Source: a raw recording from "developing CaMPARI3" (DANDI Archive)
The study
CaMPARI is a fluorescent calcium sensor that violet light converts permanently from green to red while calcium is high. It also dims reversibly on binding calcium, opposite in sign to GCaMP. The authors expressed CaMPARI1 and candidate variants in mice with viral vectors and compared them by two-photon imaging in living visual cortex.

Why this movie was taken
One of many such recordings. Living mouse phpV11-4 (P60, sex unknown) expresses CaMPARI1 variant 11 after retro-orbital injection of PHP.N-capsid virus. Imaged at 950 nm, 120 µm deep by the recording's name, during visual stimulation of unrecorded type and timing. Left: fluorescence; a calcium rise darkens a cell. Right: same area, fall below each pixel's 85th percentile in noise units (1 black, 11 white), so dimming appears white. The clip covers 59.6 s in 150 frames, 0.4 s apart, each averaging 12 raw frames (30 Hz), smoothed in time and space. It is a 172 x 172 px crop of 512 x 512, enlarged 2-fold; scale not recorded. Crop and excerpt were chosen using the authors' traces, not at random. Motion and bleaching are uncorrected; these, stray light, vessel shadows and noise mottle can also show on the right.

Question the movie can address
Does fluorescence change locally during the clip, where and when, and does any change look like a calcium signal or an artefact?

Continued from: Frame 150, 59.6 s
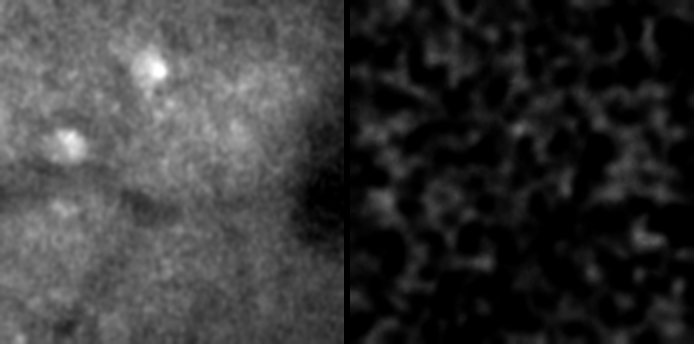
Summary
Neurons here express CaMPARI1 variant 11. Spiking admits calcium, which binds the sensor and dims it; pumps and exchangers then clear the calcium and the sensor brightens again. The upper bright cell probably did this three times. It dimmed after 1.6 s, was darkest at 4.0 to 5.6 s and had partly recovered by 11.6 to 12.0 s. It dimmed again by 12.8 s, peaked near 14.0 s and cleared by 17.6 s. After a quiet period of nearly twelve seconds, a third event began near 29.2 s, was strongest from 31.6 to 32.8 s and faded unevenly until about 41.6 s. Against its surroundings the cell then stayed about 4% dimmer than in its quiet period, with weak further dips near 47 to 49 s and 52 s, and fully recovered only by about 55.6 s. It was also already dimmer than its quiet level when the clip began.

A structure in the neuropil between this cell and the large vessel dimmed from 28.8 s, peaked at 30.0 to 30.4 s and was lost by 32.0 s. The left-hand cell gave no response of its own. The whole field also changed: it darkened by about 5% between 0.8 and 2.4 s, by a further 3 to 4% between 22 and 26 s, recovered largely by 55 s and dipped again at 57 s. Both cells shared these changes. Focus, excitation, blood absorption or weak shared activity could cause them.

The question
The movie answers this partly. Fluorescence does change locally, and the best calcium signals are the upper cell's three events (4.0 to 5.6, 14.0 and 30.4 to 33.2 s) and the neuropil structure's single event (29.2 to 30.8 s). Each stays in one place, reverses at least in large part, and remains after allowing for the field-wide changes: about 7, 6, 10 and 9% against the surroundings, while other patches of tissue rarely fall by more than about 4%. Sideways movement was too small to explain them; a local focus change cannot be fully excluded. The upper cell's process dimmed by about 7% at 40.4 to 40.8 s and remains undecided between dendritic calcium and a focus shift. The cell's partial dimming from 42 to 53 s could be residual calcium or a lasting focus change. The vessel-side patch at 59.6 s looks more like artefact. With motion uncorrected, no independent calcium or spike measure and no stimulus times, the movie cannot prove firing or a visual response.

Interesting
1. The upper cell recovered from its second event in about three and a half seconds, but took about eight seconds to recover partly from the first and more than twenty to recover fully from the third. Purified CaMPARI1 releases calcium with a half-time of about 2.4 s (PMC6202339), which fits the second recovery; variant 11 may differ. Slow sensor release alone therefore cannot explain the others, and intermittent spiking probably prolonged them. I am moderately sure the recoveries differ, less sure why. Recording spikes electrically during imaging would test this.

2. The neuropil structure dimmed about a second before the upper cell's third event. Shared input or a connection could order them this way, but a single coincidence makes this a guess, and the structure may be a weakly expressing cell body or a dendrite. Repeated stimulus trials with a structural label and focus tracking would identify it and test the order.

3. The left-hand cell followed only the field-wide changes. It could be untuned to the stimulus, quiet, of another type, or too strongly loaded with sensor to report calcium well. I am fairly sure that no large response occurred, but not of the cause. Varied stimuli, a cell-type marker and a second calcium indicator in another colour would separate these.

